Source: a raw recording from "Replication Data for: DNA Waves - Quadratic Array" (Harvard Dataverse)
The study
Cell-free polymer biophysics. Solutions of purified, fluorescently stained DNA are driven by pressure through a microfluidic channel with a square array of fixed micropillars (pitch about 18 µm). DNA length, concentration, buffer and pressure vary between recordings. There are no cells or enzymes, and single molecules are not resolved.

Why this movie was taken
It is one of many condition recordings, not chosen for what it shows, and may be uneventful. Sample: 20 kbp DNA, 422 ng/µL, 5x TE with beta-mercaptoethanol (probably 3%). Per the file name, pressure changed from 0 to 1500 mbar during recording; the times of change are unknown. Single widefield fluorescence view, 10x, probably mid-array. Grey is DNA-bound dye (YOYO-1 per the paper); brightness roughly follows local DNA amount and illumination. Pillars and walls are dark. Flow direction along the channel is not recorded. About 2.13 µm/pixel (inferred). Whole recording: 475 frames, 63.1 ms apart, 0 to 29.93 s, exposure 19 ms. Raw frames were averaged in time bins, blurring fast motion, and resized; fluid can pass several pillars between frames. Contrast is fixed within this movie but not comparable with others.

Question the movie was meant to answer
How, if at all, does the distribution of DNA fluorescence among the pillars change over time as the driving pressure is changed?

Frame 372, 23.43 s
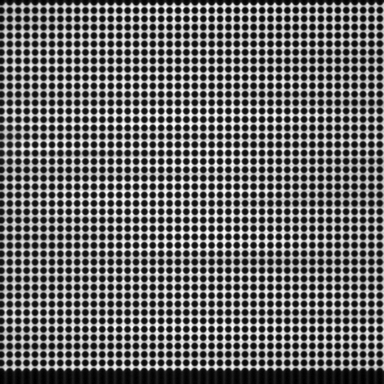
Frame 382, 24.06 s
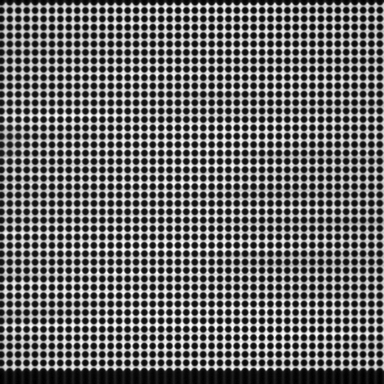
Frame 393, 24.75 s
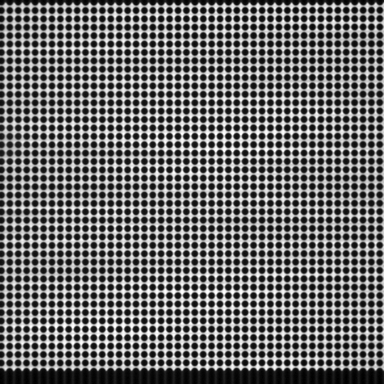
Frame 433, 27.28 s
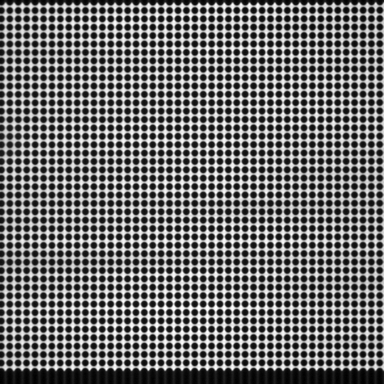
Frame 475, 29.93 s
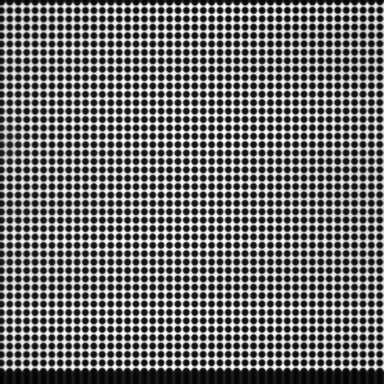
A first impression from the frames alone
Fine lanes fade within about 2 s near rest while the broad cross-channel difference stays. The notes report that the remaining one- to two-gap lanes fade over about 2 s while the solution moves only about 0.1 to 0.25 mm/s, yet one half of the channel ends about 5% richer than at the start. Diffusion across one 18 µm pitch should take far longer than 2 s for chains this large. The fine lanes may therefore be largely differences in chain alignment that relax, and the broad difference real DNA amount. That would separate two quantities that fluorescence mixes during fast flow. Drift of lanes out of view, or shear between lanes, is the competing explanation.

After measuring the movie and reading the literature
Narrow DNA streaks fade, but a remnant persists
As DNA solution coasts to a near stop among tiny pillars, its narrow bright and dark streaks fade over several seconds, yet in a second recording that does almost stop most of the remaining streaks barely change, so relaxing of stretched molecules cannot be the whole story.

What would decide the proposed meaning is missing: polarisation images, a hold at constant low speed, and minutes at rest. The fading itself is real but weaker than stated.

As pressure falls, the DNA solution slows, and narrow streaks along the flow lose contrast faster than the broad difference across the channel. Between 26.8 and 29.9 s fine contrast falls from 1.5% to 0.9% and broad contrast from 2.3% to 1.7%. The upper half stays 3.9% brighter than the lower. Moving with the fluid, the same material keeps about two thirds of its finest contrast and nearly all of its broadest over 2 s, and 14 of 17 lanes weaken, so drift out of view is not enough. But lanes do not vanish in 2 s, decay is graded with width, and the solution is still moving at about 130 um/s near the end.

The companion 0-2000 mbar recording gets closer to rest, slowing from about 48 to 12 um/s. There the remaining lanes persist: over 2.5 s all 19 lanes keep their sign and 15 of 19 keep more than 80% of their contrast. The reference image did not supply this pattern. Chains of this length should relax within a second or so (inference; longer lambda DNA is quoted at 1.43 s). So fine lanes are not all alignment; in this one movie a part is lasting, most simply DNA amount.

What removes the rest is open. Blending between neighbouring rows would erase narrow lanes first, and a neighbour-exchange model predicts row changes better than relaxation to the mean in 3 of 4 windows, though by little. Against it, few bright lanes lose absolute brightness (3/8, 1/9, 2/9, 0/9), and the lane I first followed was not typical. Fading rate follows speed in the 0-2000 movie but not in the main one (r = 0.24). A brightness term that follows speed would look the same while flow decelerates, and brightness within each pillar cell does redistribute.

Frame averaging blurs along the flow, not across lanes, and is constant in time, so it would not create the fade; my averaging along the flow and shear between rows can exaggerate it.

The nearest papers opened, from the same group, describe concentration and extension changing together, dead zones without DNA, and mixing beyond diffusion. None of the passages read gives lane decay on slowing, and the source paper could not be opened. What is left as new is small: the timing of fading, and a fine remnant that outlasts the flow in one recording.

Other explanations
1. Fine lanes entirely relaxing chain alignment, the strong form of the first reader's idea. For: mean brightness drops about 7-10% at onset and recovers, so speed-linked brightness exists. Against: lanes last near rest (19/19 same sign, 15/19 above 80%). About 0.05.
2. The part lost during slowdown is speed-following brightness (alignment, or redistribution within a pillar cell). Not excluded: speed falls roughly exponentially, so contrast = A + B x speed gives the same rate-speed relation as blending. Within-cell redistribution is seen: zones between pillars along the flow go 0.997 to 0.944 while throats reach 1.064. About 0.4 as main cause of the loss.
3. Drift or shear between rows alone. Contrast also falls along material paths, but row speeds differ (upper 36, lower 61 um/s at 27.1 s in the 0-2000 movie), so shear contributes. As sole cause about 0.05.
4. Molecular diffusion alone. Rates do not follow k squared and change with speed; it may account for some of the residual 0.02-0.03/s. About 0.05.
5. Bleaching, focus, saturation, registration: frame mean drifts about 0.1% in 1.9 s at rest, saturated pixels excluded, registration stable. About 0.03.
Processing: raw frames were averaged in threes (63 ms), which smears 300 um/s motion by about one pitch along the flow, not across lanes; resizing and 8-bit gamma are constant in time. These would not create a fade across lanes. My own averaging along the flow and row-uniform tracking can lower apparent retention.

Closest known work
Nearest: PMC10893274 (opened, passages read). Same: group, 5x TE, YOYO-1, quadratic arrays; waves as joint concentration and extension, polarisation near zero at low flow, DNA-depleted gaps. Different: lambda DNA (tau 1.43 s) rather than 20 kbp; the passages read give no lane decay on slowing. Left as new: only the timing of fading and the remnant near rest.
PMC10603618 (opened, passages read): same group, triangular pillars, lambda DNA; stable DNA-depleted dead zones at low speed and mixing far above diffusion; no decay on stopping in the passages read.
PMC9611613 (opened, passages read): DNA separation in pillar arrays, elastic fluctuations mentioned.
PMC4643225 (opened, passages read): relaxation of labelled polymer in a contraction channel, no pillars.
PMC5430809 (opened, passages read): elastic turbulence in DNA solution in a rheometer, no fluorescence lanes.

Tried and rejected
Correlation velocities locked to a fixed pillar pattern: about -21 um/s after 28 s in the main movie, and about -33 um/s after 27 s in the 0-2000 movie. The x-smoothed gradient fit replaces them: 129 um/s and 12 um/s at 29.3 s. The 1.3 mm fade length is therefore withdrawn as a measurement.
Row-4 lane as proof that DNA passes to neighbours: not typical when counted.
Free row shifts ran to search limits, so the wavelength-resolved rates are not used for a diffusion law.
Dividing by the steady-flow average imprinted its own pattern and was dropped.
Shared fixed pattern between movies: end profiles do not match at row offsets -4 to +4 (r -0.46 to 0.27).
A last search was refused for quota.

